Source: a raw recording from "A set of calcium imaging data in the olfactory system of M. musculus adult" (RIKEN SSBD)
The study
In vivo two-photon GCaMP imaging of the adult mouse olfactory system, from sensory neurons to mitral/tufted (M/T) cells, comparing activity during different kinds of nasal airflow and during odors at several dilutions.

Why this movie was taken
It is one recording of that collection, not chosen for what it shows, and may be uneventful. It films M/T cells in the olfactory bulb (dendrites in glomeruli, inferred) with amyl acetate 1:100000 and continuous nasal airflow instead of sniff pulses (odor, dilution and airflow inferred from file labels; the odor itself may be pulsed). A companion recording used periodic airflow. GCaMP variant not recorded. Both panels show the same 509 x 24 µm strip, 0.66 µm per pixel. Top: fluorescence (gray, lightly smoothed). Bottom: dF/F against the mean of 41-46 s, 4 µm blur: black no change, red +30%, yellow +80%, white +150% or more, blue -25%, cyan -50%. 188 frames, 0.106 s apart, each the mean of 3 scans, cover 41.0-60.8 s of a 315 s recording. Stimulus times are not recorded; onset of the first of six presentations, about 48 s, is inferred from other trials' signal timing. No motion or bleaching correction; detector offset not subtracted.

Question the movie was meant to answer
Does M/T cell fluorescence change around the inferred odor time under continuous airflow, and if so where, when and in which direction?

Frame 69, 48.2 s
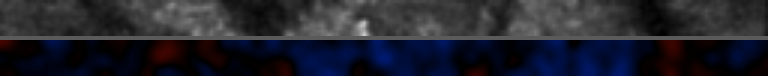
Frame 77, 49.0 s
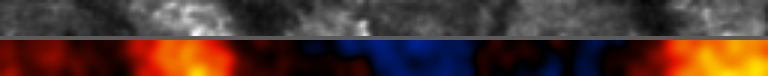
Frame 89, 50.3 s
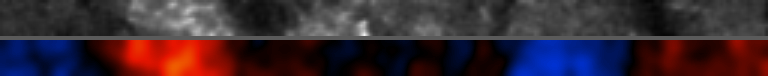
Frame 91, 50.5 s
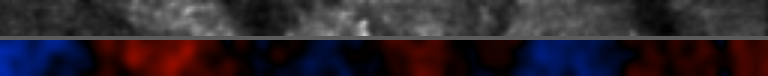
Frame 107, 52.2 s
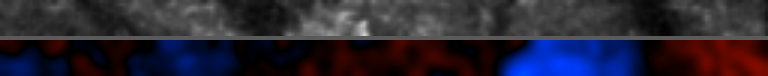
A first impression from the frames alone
A dilute odor drives two separate glomeruli in two waves 0.6 s apart under steady flow, possibly amplifying cycles already under way. Seen in frames: both tufts jump within one frame at 49.0 s, average about 135% and 125% above their means by 49.3 s, ease at 49.6 s, peak again at 49.9 s and collapse by 50.3-50.5 s. The second patch also had a small rise of about 16% at 48.5 s and lingered near 15% at 50.6-50.9 s, so weak peaks at roughly similar spacing flank the two large ones. Tufts between the pair do not share these amplitudes. Established: sensory neurons and the bulb can follow airflow cycles, and glomeruli differ in receptor affinity. Inference: odor may raise the gain of a hidden cycle (residual breathing, fluctuating flow or odor supply, or a network rhythm) instead of adding one smooth pulse. Steady flow was meant to remove such pacing, so the double peak is unexplained. Odor timing is itself inferred from signals.

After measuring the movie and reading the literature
Two-wave odor response under supposedly steady nasal airflow
In one recording, two odor-sensing relay stations in a mouse's olfactory bulb brightened together twice, 0.6 seconds apart, although airflow was meant to be steady; no clear cycle was seen beforehand, and the cause, perhaps odor arriving in two puffs, could not be tested.

The deciding tests could not be run: there is no odor, pressure, breathing or valve trace, no blank, and one odor presentation per movie. The cause of the pattern is therefore untested.

What is seen is clear. In 2 of 6 patches, mitral/tufted dendrites brighten twice, peaking at 49.29 and 49.90 s in one tuft and 49.25 and 49.86 s in the other. The dip between removes 41% and 48% of the smaller peak, in the same frame in 17 of 17 column bins, and the two-wave shape exceeds all 128 off-event windows in both tufts. Motion, repeated frames, clipping and global dimming do not explain it. Averaging three scans passes 95% of a 1.67 Hz signal and would suppress a faster aliased one. Two other patches carry small peaks at similar times and two move the opposite way, so the separation from the rest is in size, not absolute.

The first reader suggested gain on a cycle already under way. At the sniff frequency, 5 of 5 tested patches fall below their 95th percentile in steady flow, while the companion periodic movie shows the cycle strongly in the same patches. This is not exclusion. Four of six patches sit at the 79-91st percentile, and injected cycles below about 0.06 dF/F are often missed. The small 48.5 s rise is an ordinary event of one tuft, not an earlier cycle.

The companion films the same field. The same two tufts respond from the same frame, for nearly the same total time (1.01-1.07 s against 1.03-1.10 s), with two sniff-driven waves. A 0.61 s interval close to the 0.60 s sniff clock suggests that the steady-flow odor was also delivered in two puffs. I give this about 45%; the record allows for pulsed odor. Against it, the common one-second duration fits a single plain pulse just as well, one interval may match by chance, and the steady-flow waves come slightly later. A bulb-made burst and rebound (about 25%) or residual breathing or flow ripple (about 20%) remain open.

Nearest in print is PMC9145232, where mitral/tufted cells follow 2 Hz odor pulses under constant total flow; glomerular calcium also follows odor plumes (PMC8127944). If the odor was pulsed, nothing here is new. If it was one smooth pulse, a two-beat response made by the bulb would be left to explain. The likely source, Iwata et al. 2017, could not be opened. The valve log or the other five presentations would settle the matter.

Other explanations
1. Network or cellular two-beat response to one smooth odor pulse (onset burst, inhibition or adaptation, rebound), or ON plus OFF, about 25%. For: response lasts about 1 s as for a plain pulse; no prior rhythm needed; two patches show opposite-direction changes during the event. Against: both tufts beat together at the sniff interval; peaks nearly equal.
2. Residual breathing or imperfectly steady flow modulating odor arrival, without strong mechanical drive, about 20%. For: steady-flow 1.667 Hz amplitude sits at the 79-91st percentile of 1.0-2.5 Hz in 4 of 6 patches, and the six-patch mean is 0.21 against a 0.5-4.5 Hz median of 0.09. Against: larger values lie elsewhere (0.25 at 1.49 Hz, 0.37 at 0.92 Hz), and patches are uncorrelated (-0.27 to 0.14, versus 0.19 to 0.87 in periodic flow).
3. The reader's gain on a hidden ongoing cycle, about 8%. Against: at 1.669 Hz, 5 of 5 patches tested fall below their 95th percentile (0.007-0.044, versus 0.127-0.245 in periodic flow), although one (0.044 versus 0.049) and another (0.023 versus 0.028) come close. Not excluded: an injected cycle of 0.06 is detected in 57/60 and 60/60 runs, but 0.04 in only 40/60 and 45/60 and 0.02 in 23/60 and 30/60. A cycle below about 0.06, or a drifting one, could be missed.
4. Motion, focus, clipping, display or averaging artefact, about 2%: checks.

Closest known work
Nearest: PMC9145232 (opened): M/T cells follow odor pulses at 2 Hz and 20 Hz, in naturally breathing mice, with total flow held constant by blank valves. Same: following odor pulses near the 1.67 Hz interval, if the odor here was pulsed. Differs: electrophysiology, known pulses, breathing. Left as new: nothing if the odor was pulsed; a bulb-made two-beat response if it was not.
PMC8127944 (opened): M/T calcium in glomeruli follows odor plume fluctuations, strongest responders best. Differs: awake, sniffing, wide-field.
PMC3027679 (opened): continuous deodorized airflow never induced a slow bulbar rhythm. Same: no clear rhythm in steady flow. Differs: rat field potentials.
PMC6597857 (opened): M/T calcium transients locked to artificial inhalation. Differs: 0.25 Hz, no steady flow.
PMC12506969 (opened): secondary summary of Iwata 2017.
PMC13330860 (opened): a sniff aligns bulbar theta in humans; bears on the network rival.

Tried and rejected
- Ongoing 0.6 s cycle around the odor in steady flow: not detected at the fixed clock frequency, with a measured sensitivity limit near 0.06 dF/F.
- Flanking weak peaks as extra cycles: ordinary events, not shared by both tufts.
- Motion, repeated frames, clipping, global dimming, frame averaging: not found as likely causes.
- My earlier statement that non-responding patches show no matching rhythm: withdrawn, since two show small peaks at matching times.
- Fixed two-wave template in the periodic movie: only rank 0/128 and 4/128 (z 2.2 and 1.7) for the two tufts, because its waves come earlier and closer together than the template; the waves are clear by spline peaks.
- Spline spacing in the periodic movie is 0.51-0.56 s, shorter than its own 0.60 s clock, so peak spacing has an error of about a frame.
- Crude deconvolution (decay 0.2-0.45 s): drive falls and rises again, but the true decay is unknown.
- Best-fit frequencies in steady flow differ between patches (1.40-1.90 Hz) and predict nothing useful.
- Percentages rebuilt from panel colors: output cut off, not used.

